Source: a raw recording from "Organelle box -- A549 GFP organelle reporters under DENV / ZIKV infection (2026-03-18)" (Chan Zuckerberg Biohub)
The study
Live A549 human lung adenocarcinoma cells, each well carrying one GFP-tagged organelle marker, are imaged in 3D every 6 h on a spinning-disk confocal, in two uninfected wells, one dengue-virus well and one Zika-virus well per marker. The collection pairs organelle reporters with label-free phase during infection.

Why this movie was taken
It is one of 9 fields from dengue-virus well C6 with this marker; 18 uninfected fields (wells A6, B6) and 9 Zika fields (D6) are the comparison. Fields of one well may overlap and are not independent replicates. Left panel: GFP-RAB11A, marking recycling endosomes, as a maximum projection that may not span the whole cell depth, shown at fixed contrast with gamma 0.7; the brightest parts can saturate. Right panel: one plane of phase reconstructed from brightfield, same field. Scale 0.353 µm per pixel. Four frames, at 0, 6, 12 and 18 h after the first; filming began a few hours after virus was added, dose not given. No channel reports which cells are infected. Cells can move, divide or detach unseen between frames. Bleaching, drift and focus are uncorrected. The field was not chosen for what it shows and may be uneventful.

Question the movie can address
Do RAB11A-GFP distribution and brightness, cell shape or cell number change over 18 h in this dengue-virus well, and does any change differ from the uninfected wells?

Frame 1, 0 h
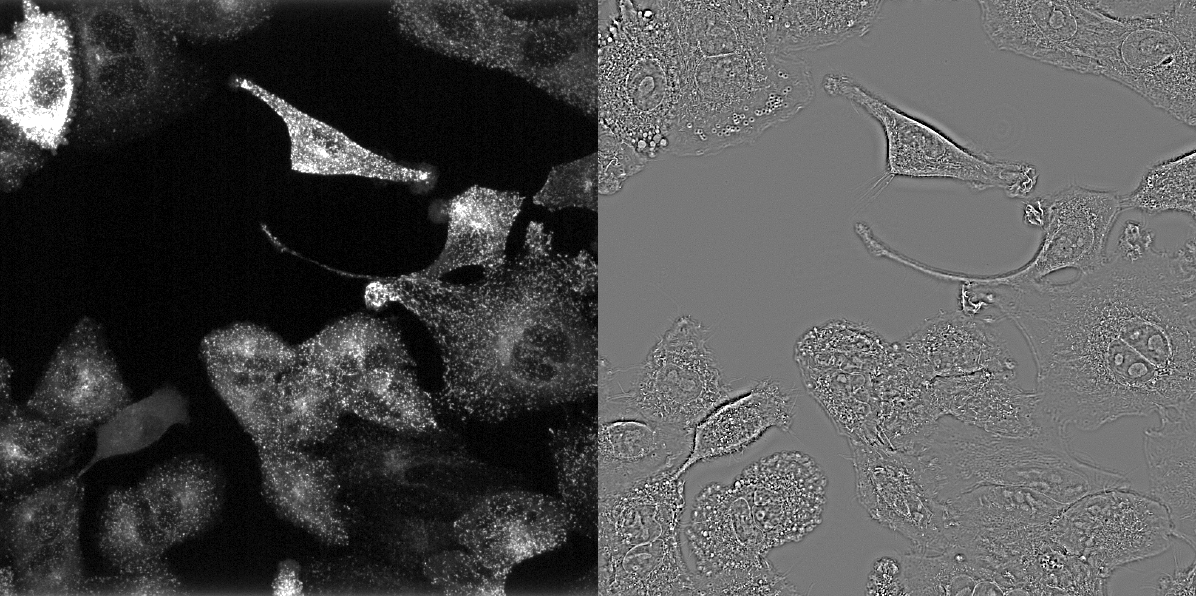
These A549 cells carry GFP-RAB11A, a small GTPase that cycles between a GDP-bound cytosolic pool and a GTP-bound pool on recycling endosomes. In other cells, its effectors couple these vesicles to dynein and myosin V [myosin: PMC6328864], so they gather near the centrosome and return receptors and integrins to the surface. Dengue virus typically enters by endocytosis, replicates on ER membranes and leaves through the secretory pathway. In Vero cells some dengue strains pass through Rab11 recycling endosomes on the way in while another goes to late endosomes [PMC3436767], so an effect on this organelle is plausible but may depend on strain.

At this first time point, a few hours after virus was added, the recycling system looks intact. Most cells hold RAB11A on many separate puncta, and several also concentrate it beside the nucleus, probably at the pericentriolar recycling compartment. Puncta extend into the long processes: the spindle-shaped cell has bright clusters at both ends and a large neighbour has one in a narrow protrusion, suggesting transport toward extending or retracting ends. One small spindle cell instead has mostly diffuse signal, perhaps a larger cytosolic pool. Reporter level differs greatly between cells, and one is bright enough to saturate, so brightness cannot identify infection. That bright cell already has blebs along its margin.

The culture is subconfluent, with flat, spread cells bordering a large cell-free gap. Several small crumpled bodies sit at or beside the tips of cell processes, so they are probably ruffled or retracting ends rather than dying cells; similar ones occur in the uninfected wells.

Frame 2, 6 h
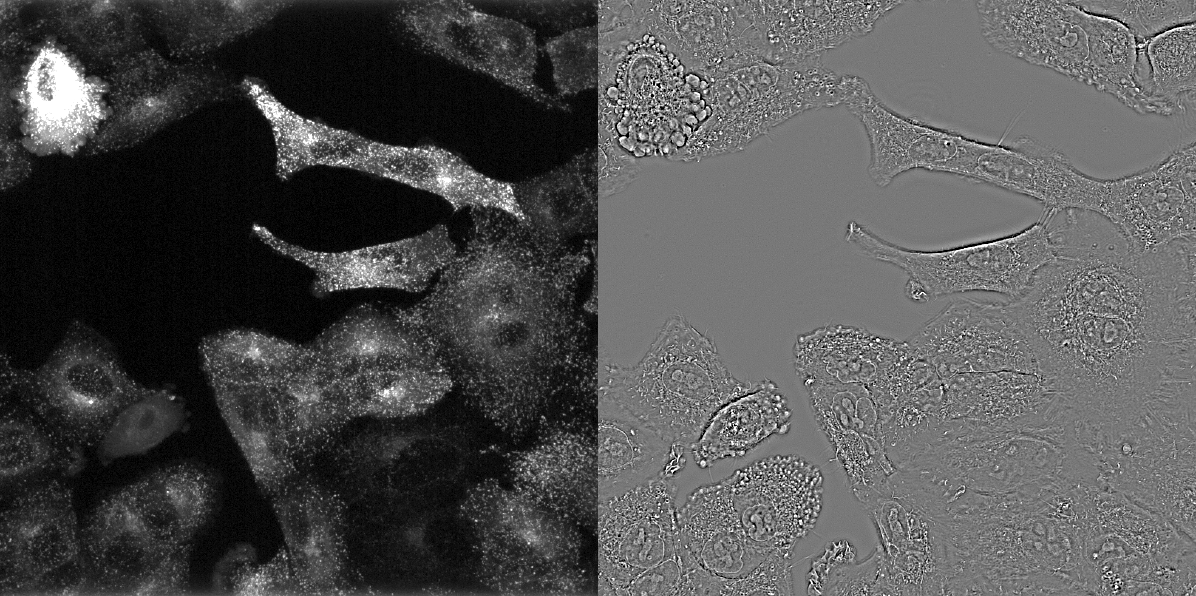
The cells keep migrating and reshaping while their recycling system stays punctate. The tailed cell, if it is the same one, has moved its body and nucleus about 30 µm along its thin process while the tip stayed nearly in place, so the process is now thicker and about a third as long. The process may have been the front, and the RAB11A cluster now at its tip would fit recycling toward a leading end, where other migrating cells return integrins [PMC5739595]; but a thin tail trailing from a broad body is also the usual form of an undetached rear, toward which the cell could have turned back. The upper spindle cell has become a longer strip with two nuclei, each with its own RAB11A focus, suggesting an unseen division or a second cell joining it.

A few cells show a stronger juxtanuclear RAB11A focus, most clearly one whose broad patch has become a crescent beside its nucleus, but other foci are unchanged or weaker. This looks like cell-by-cell drift of the pericentriolar pool, or focus shifts, rather than a general clustering.

The saturated high expresser has pulled in and its blebs have spread around the whole margin, yet a nuclear outline remains, favouring stress or contraction over mitosis; early death is possible. The diffuse cell has lost its thin process, blebbed and stayed diffuse. None of this identifies dengue as the cause.

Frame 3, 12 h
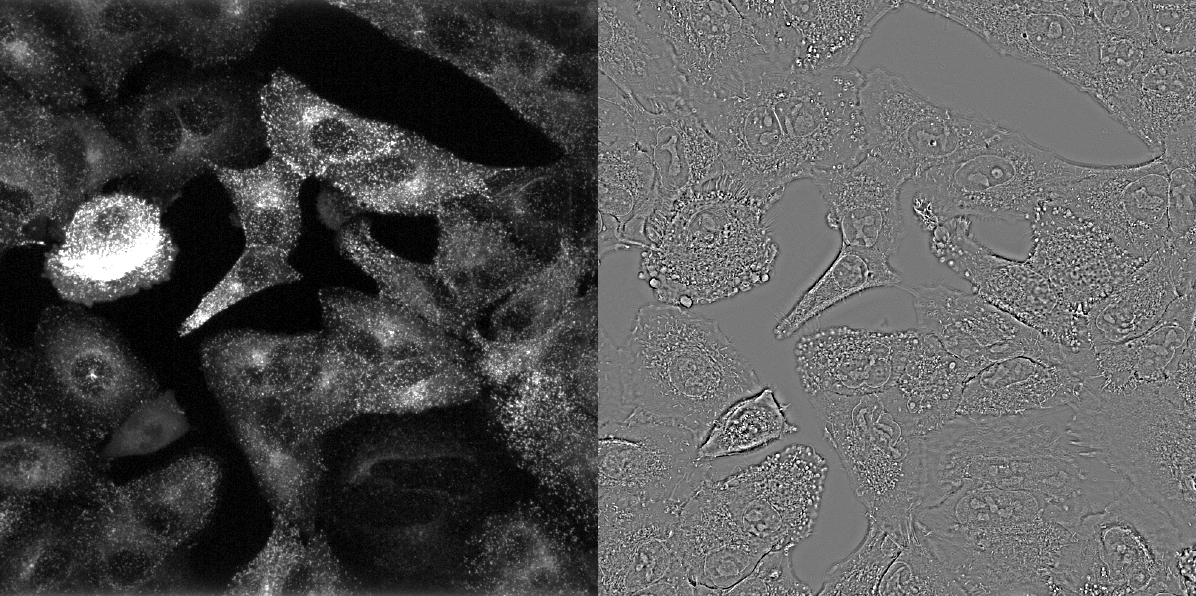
The cells are closing the gap by spreading and migrating, and now cover about nine tenths of the field against three quarters before. The two-nucleus strip has flattened into a broad, polygonal pair with well-separated RAB11A puncta and a focus beside each nucleus. Two other cells now sit end to end in the gap, their juxtanuclear RAB11A foci on opposite sides of their nuclei. This mirror arrangement suggests daughters of an unseen division, perhaps of the tailed cell, repolarising away from each other; two migrating cells meeting could look the same. The lower one extends a RAB11A-rich process, consistent with recycling directed toward a protruding end.

The saturated high expresser, if it is the same cell, has moved about 55 µm into the gap and re-spread, keeping only a few blebs on its gap-facing side, so early death is now unlikely; reversible stress or contraction fits better. Its RAB11A forms a dense crescent between the nucleus and the gap. The crescent may be clustered recycling endosomes, though cell thickness and saturation exaggerate it.

Elsewhere, one cell has exchanged its crescent for a sharp, star-like focus overlying its nucleus, probably pericentriolar. The diffuse cell has re-spread into an angular shape and remains diffuse. Other cells beside the gap have granular, blebbed margins but keep their puncta. There is no field-wide RAB11A redistribution or cell loss that would point to dengue.

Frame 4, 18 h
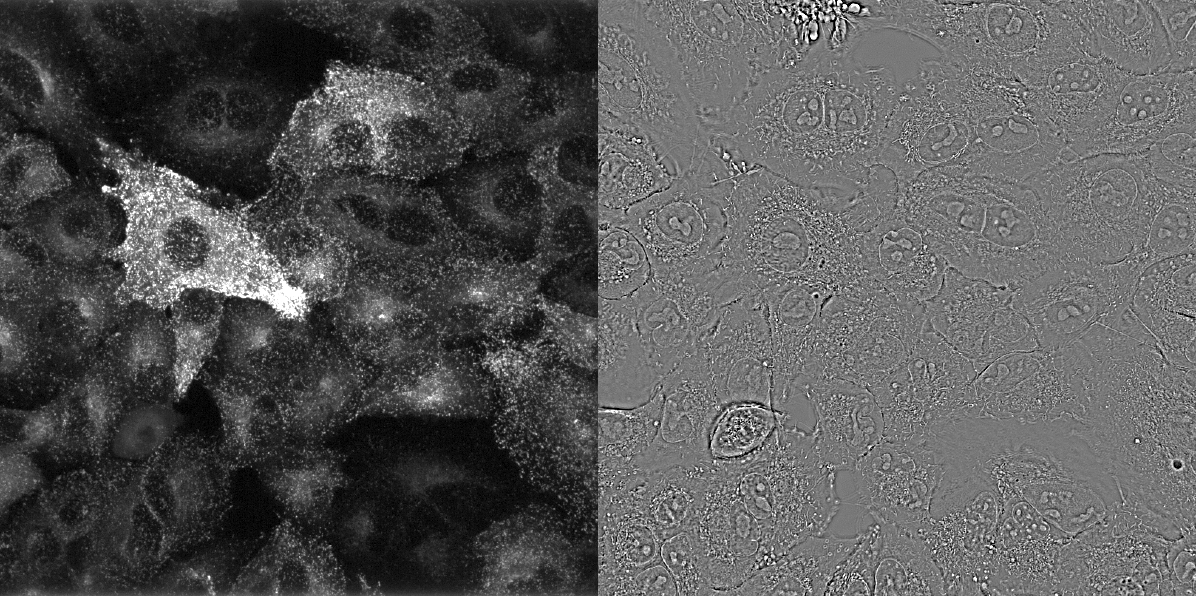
The cells have nearly closed the sheet, spreading and crowding in until only small gaps remain. About 50 nuclei are in view, against about 30 at 0 h, so unseen divisions, immigration or both have added cells.

The high expresser, recognisable by its brightness, has moved a further 35 µm or so across the former gap, doubled its spread area and become a polarised cell. Its dense juxtanuclear crescent has dispersed into puncta throughout the cytoplasm, with a new saturated cluster at the tip of one process. RAB11A carriers have probably been redirected outward along microtubules, and the crescent was a passing state of a contracted cell. Flattening also thins the projected signal, so part of the change may be geometry.

The end-to-end pair probably now flanks it: a tapered cell below keeps a RAB11A-rich process, while the proposed partner beside it is harder to identify. The diffuse cell has drawn in its corners and become a compact oval, still diffuse. A blebbing mass with little RAB11A signal has appeared where a granular cell bordered the gap, and may be that cell contracting or dying.

Neighbours keep ordinary puncta and juxtanuclear foci, so nothing here points specifically to dengue. The uninfected fields examined close their gaps over the same 18 h and keep the same punctate pattern.

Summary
RAB11A cycles between cytosol and recycling endosomes. In other cells its effectors link these vesicles to motors, which gather them near the centrosome or send them outward to return receptors and integrins to the surface. At 0 h most of these A549 cells carried scattered RAB11A puncta, some with a juxtanuclear cluster, and bordered a wide gap. By 6 h the spindle-shaped cells had reshaped, one now a strip with two nuclei, and the brightest expresser had contracted and blebbed more widely; juxtanuclear foci strengthened in a few cells and not in others. By 12 h cells were spreading into the gap, a pair lay end to end with RAB11A on opposite sides of their nuclei, and the presumed high expresser had re-spread with a dense juxtanuclear crescent. By 18 h the sheet was nearly closed and more nuclei were in view. The high expresser was now polarised, with puncta throughout its cytoplasm and a cluster at one tip. Recycling traffic probably reorganised with cell shape and migration.

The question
Partly. Cell shape and number clearly change: cells cover about 70% of the field at 0 h and over 99% at 18 h, and nuclei rise from about 30 to about 50, through unseen division, immigration or both. RAB11A distribution changes in individual cells, most strongly in the high expresser (6, 12 and 18 h), but puncta density stays near 105 to 121 per 1,000 µm², with no field-wide collapse or dispersal. Median reporter brightness in cells rises about 19%, which expression, crowding, focus and bleaching could all affect. Four uninfected fields from two wells behave alike: cover goes from 62–82% to 97–100%, puncta density from 104–120 to 113–133, and brightness rises 4–23%. Juxtanuclear contrast falls modestly in all of them, as it does here. One uninfected field counted by eye went from about 35 to about 50 nuclei. Blebbing cells and ruffled tips also occur without virus. So no difference from the controls was found. With few, non-independent fields and infected cells unmarked, a subtle effect or one confined to infected cells is not excluded, and lack of obvious damage does not show that infection failed or spared recycling.

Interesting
1. The high expresser's RAB11A goes from a juxtanuclear crescent at 12 h to dispersed puncta and a tip cluster at 18 h, while its spread area doubles. Recycling carriers may shift outward as a cell polarises. Confidence is moderate for the change, low for the mechanism, because saturation and cell thickness contribute. Image every few minutes with centrosome and microtubule markers, then inhibit dynein or myosin V.

2. One small, compact cell keeps mostly diffuse RAB11A throughout while its neighbours stay punctate and spread. It may hold more GDP-bound RAB11A, be stressed, or have puncta hidden by its thickness. The persistence is fairly certain if it is the same cell; the cause is not. Test with z-stacks, photobleaching recovery, a viability dye and dengue NS3 or envelope staining.

3. Several cells show closely paired nuclei, and one such pair, beside the high expresser at 0 h, can be recognised at all four times by the same cluster of refractile vesicles. Staying together for 18 h favours a binucleate cell, from failed cytokinesis, over recent daughters. Loss of RAB11 function produces binucleate HeLa cells [PMC12395799], so the reporter could disturb abscission, but paired nuclei also persist in an uninfected well, so dengue is not needed. Confidence is moderate for persistence, low for the cause. Use membrane and DNA markers with faster imaging, comparing infected, uninfected and reporter-free cells.

